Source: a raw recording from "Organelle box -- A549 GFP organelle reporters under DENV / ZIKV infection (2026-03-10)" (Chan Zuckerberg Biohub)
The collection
Live A549 human lung adenocarcinoma cells, each well carrying one GFP-tagged organelle marker, were imaged in 3D every 6 hours on a spinning-disk confocal, with Dengue virus, with Zika virus, or uninfected (two wells). With this marker there are 16 Dengue fields (well C3), 15 Zika fields (D3) and 31 uninfected fields (A3, B3). Fields of one well may overlap and are not independent replicates.
This movie: one field of Dengue well C3. Left, GFP-tagged ACTB, a marker for the actin cytoskeleton, as the archive's maximum projection, which may not span the cells' whole depth; gamma 0.7, and the brightest parts can saturate. Right, label-free phase reconstructed from brightfield, one plane. There are 4 frames, at 0, 6, 12 and 18 h after the first; filming began a few hours after virus was added, dose not given. Scale 0.353 µm per pixel. No channel reports which cells are infected. Cells can move, divide or detach unseen between frames. Bleaching, drift and focus are not corrected. The field was not chosen for what it shows and may be uneventful.

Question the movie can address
In a Dengue-exposed well, do cell shape, cell number, GFP-actin distribution or phase texture change over 18 h, and do they differ from uninfected fields?

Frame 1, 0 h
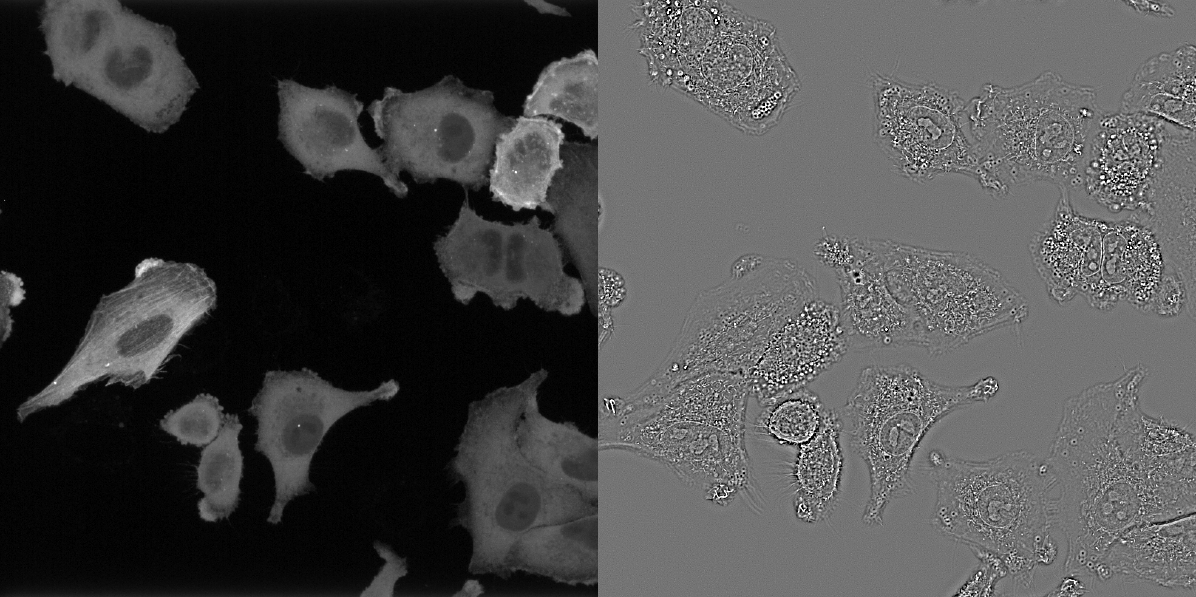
These A549 lung carcinoma cells constantly rebuild their actin: monomers polymerise into branched networks that push the edge outward, and into myosin-containing bundles that pull on adhesions. GFP-ACTB reports both the filaments and the soluble monomer pool, so most labelled cells show a diffuse cytoplasmic haze with a dimmer nucleus. Phase also reveals several well-spread cells with little or no GFP, so marker brightness varies with expression and cannot be read as actin content alone.

The culture is sparse and mostly adherent. One elongated cell carries parallel stress fibres along its axis, with a broad, folded end opposite a tapering tail, an arrangement that suggests polarised migration. Fine spikes fringe it and a small cell nearby, either filopodia or retraction fibres. That small cell touches a compact, rounder neighbour; they may be recent daughters, though no division was seen. Another GFP outline holds two nuclei pressed back to back, with separate envelopes in phase and granules packed on their outer sides: either one binucleate cell or two daughters still tightly joined. Granule-packed cells sit beside smoother ones, reflecting vesicle or lipid load, cell thickness, or both.

Dengue is known to enter mainly by endocytosis (PMC2653518, in HepG2 cells) and to replicate on ER membranes (PMC6789530). The movie asks whether shape, actin or survival then shifts. Nothing here identifies infected cells, and this variety could equally be ordinary A549 heterogeneity, so it serves as the baseline.

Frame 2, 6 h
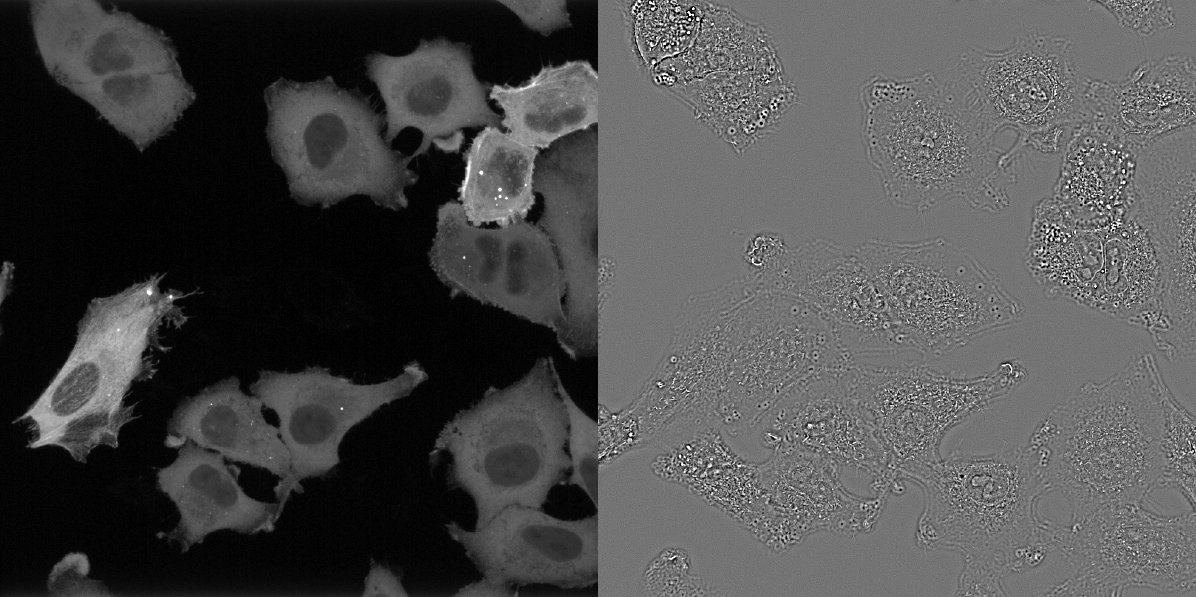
The cells are mainly spreading and rearranging their contacts, with no obvious loss of adhesion. The two small, touching cells have flattened into broad cells, and one now meets the neighbour beside it. Re-spreading after an unseen division would explain this, as would late attachment. Fine GFP puncta are now visible inside them; thicker cytoplasm may have hidden such spots before. Next to the stress-fibre cell, a GFP-poor, granule-packed cell has given way to a broad, smooth one, probably the same cell flattened, although phase texture is softer across this field and in most uninfected fields at this time point, so some of the smoothing is probably focus.

The stress-fibre cell has reorganised its polarity. Its nucleus lies about 30 µm closer to the former tail, which has widened into a thin, fibre-bearing lamella, while the once broad end is now ragged and spiky, probably with retraction fibres. My earlier reading of that broad end as a lasting front therefore needs correcting. Actomyosin contraction and new adhesions probably drove the switch.

The paired back-to-back nuclei remain together with distinct envelopes, which leaves a binucleate cell and two joined daughters equally possible. The compact, granular cell has gained bright actin puncta, possibly endocytic or small filament clusters. All this fits ordinary A549 motility; none of it points to Dengue.

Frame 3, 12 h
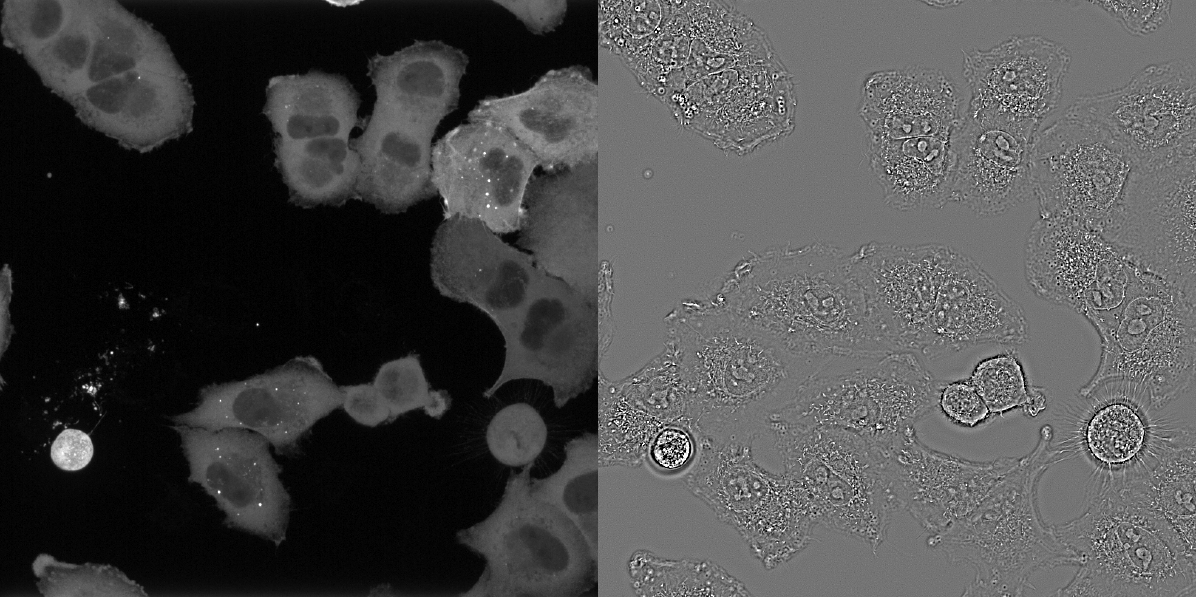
Division and one probable death now dominate. Several cells have entered or completed mitosis: one has rounded to about 21 µm on radial retraction fibres, the tethers a mitotic cell leaves as its cortex contracts, and a narrow central slit that excludes actin is probably its aligned chromosomes. A small, rounded, touching pair replaces the tailed cell and is probably its daughters. Elsewhere, two formerly mononucleate cells have given way to what look like two adjacent nuclear pairs, suggesting two more unseen divisions.

The stress-fibre cell is most likely the bright, compact sphere, with GFP-rich fragments left across its former footprint. Its stress fibres are gone, and it has probably torn free of its adhesions. Its dense texture, smaller size (about 15 µm) and lack of a chromosome slit favour dying or detaching over mitosis, though I cannot exclude the latter.

The back-to-back nuclei have moved apart, from about 10 to 19 µm between centres, which favours two joined cells over one binucleate cell. The compact, GFP-rich cell has spread and now carries many puncta, and those in the two formerly small cells are brighter and somewhat more numerous; comparable puncta occur in uninfected fields, so they are not specific to infection. One possible death cannot be assigned to Dengue, and the continued proliferation argues against widespread early damage.

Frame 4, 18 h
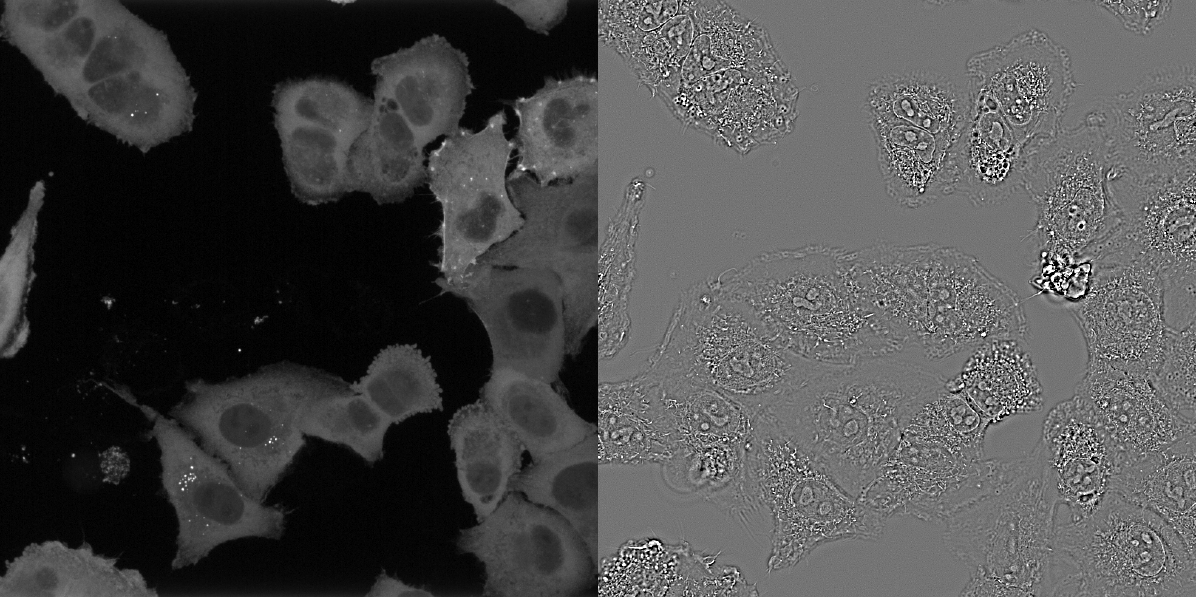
The rounded GFP-bright cell has now clearly died. It has collapsed to a granular remnant about 12 µm across with roughly a tenth of the sphere's GFP, beside a pale balloon in phase, so its membrane probably ruptured and let soluble actin escape; this largely rules out mitosis. A refractile, GFP-poor clump beside the right-hand group may be a second corpse, or debris that settled there. It lies where one of the two cells with back-to-back nuclei had been. The dim cell there now has a single nucleus, so the pair was probably two cells, and the missing partner either moved away or became this clump.

Meanwhile the small touching pair is re-spreading unevenly: one cell has flattened while the other stays compact, granular and fringed with short protrusions, which still fits daughters. The mitotic cell's retraction fibres are gone. One flattened cell and one compact, granule-packed cell meet at its place, consistent with completed division, though its daughters cannot be traced with certainty.

In the two cells beside the corpse, puncta that were scattered now cluster near the nucleus, as endosomes or lysosomes carried inward on microtubules would. Engulfed GFP debris is a tempting source, but the puncta predate the death, and an uninfected cell also shows puncta beside its nucleus, so ordinary trafficking or internal aggregates are possible.

Overall, death stays localised and most cells keep spreading. Cell cover grows about as in uninfected fields, and nothing marks the dead cells as infected.

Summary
A549 cells move and divide by remodelling actin: polymerisation pushes the edge outward, while myosin-bearing bundles pull on adhesions and, in mitosis, the cortex rounds the cell. At 0 h the sparse culture already varied in shape, granularity and GFP-ACTB level, and some cells had almost no signal. By 6 h the two small touching cells had flattened, and the stress-fibre cell had probably reversed its polarity, its nucleus shifting about 30 µm as its former tail widened into a lamella. By 12 h one cell had rounded on radial retraction fibres and the tailed cell had given way to a small rounded pair, while new nuclear pairs suggested other divisions between frames. The stress-fibre cell had probably become a compact sphere, leaving GFP-rich fragments behind. By 18 h one cell of the pair had flattened while the other stayed compact, two cells met at the mitotic site, and the sphere had collapsed to a dim remnant; a refractile clump may be a second corpse. Most cells stayed adherent and spread throughout, so the culture kept growing around at least one local death.

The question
This movie answers partly. Shape changed in every interval, and labelled nuclei rose from about 15 to about 21, from division and possibly from cells entering the field. GFP-actin changed locally: the dying cell lost its stress fibres between 6 and 12 h, and puncta appeared in two cells by 6 h, brightened by 12 h and clustered by 18 h. Phase granularity fell in some cells and rose in others; the softer texture at 6 h recurs in three of four uninfected fields, so it is probably imaging.

Against those four fields (two wells), no bulk difference stands out. The area covered by cells in phase grew 1.3-fold here and 1.3 to 1.4-fold in controls. GFP-covered area grew 1.3-fold against 1.35 to 1.6-fold. Spot density at 18 h, which also counts some ruffles, was about 60 per 10,000 µm² in this and a second Dengue field, against 35 to 57 uninfected, with overlapping starting values. Death is the one suggestive difference: the second Dengue field also held a blebbing rounded cell at 12 h and refractile bodies at 18 h, while I recognised no comparable corpse in the controls. Both Dengue fields share one well, infected cells are unmarked and deaths are few, so an effect of Dengue is possible but not shown. In other work on ECV304 cells, antigen-positive cells showed actin rearrangement at day 1 and most stress fibres were disrupted by day 3 (PMC2930870), so filming may simply end early.

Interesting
1. The two cells whose puncta brightened and then gathered near the nucleus are probably the touching pair from 0 h. If sisters, they may share an inherited trafficking or aggregation state; engulfed debris or infection are alternatives, but scattered and juxtanuclear puncta also occur in uninfected cells. The clustering is clear, its cause is not. Co-label LAMP1, phalloidin and Dengue envelope, filming every few minutes.

2. The dying cell's GFP-rich fragments lay where phase shows unlabelled neighbours, and their number fell from about 37 to 11 between 12 and 18 h, while signal in living cells fell only about 8%, so bleaching alone is unlikely. Neighbours may have engulfed them, though detachment or quenching would look similar. Confidence is low; 3D imaging with a membrane dye and a pH-sensitive reporter would test it.

3. Granularity tracks spreading. The compact, granule-packed GFP-bright cell looked smoother once it spread by 12 h, and at 18 h the compact cell of the re-spreading pair and the compact cell at the mitotic site were more granular than their flattened neighbours. Cell thickness may therefore set phase texture more than infection does. Confidence is moderate for the pattern and low for its cause. Lipid-droplet dye and thickness measurements, alongside viral staining, would separate these.

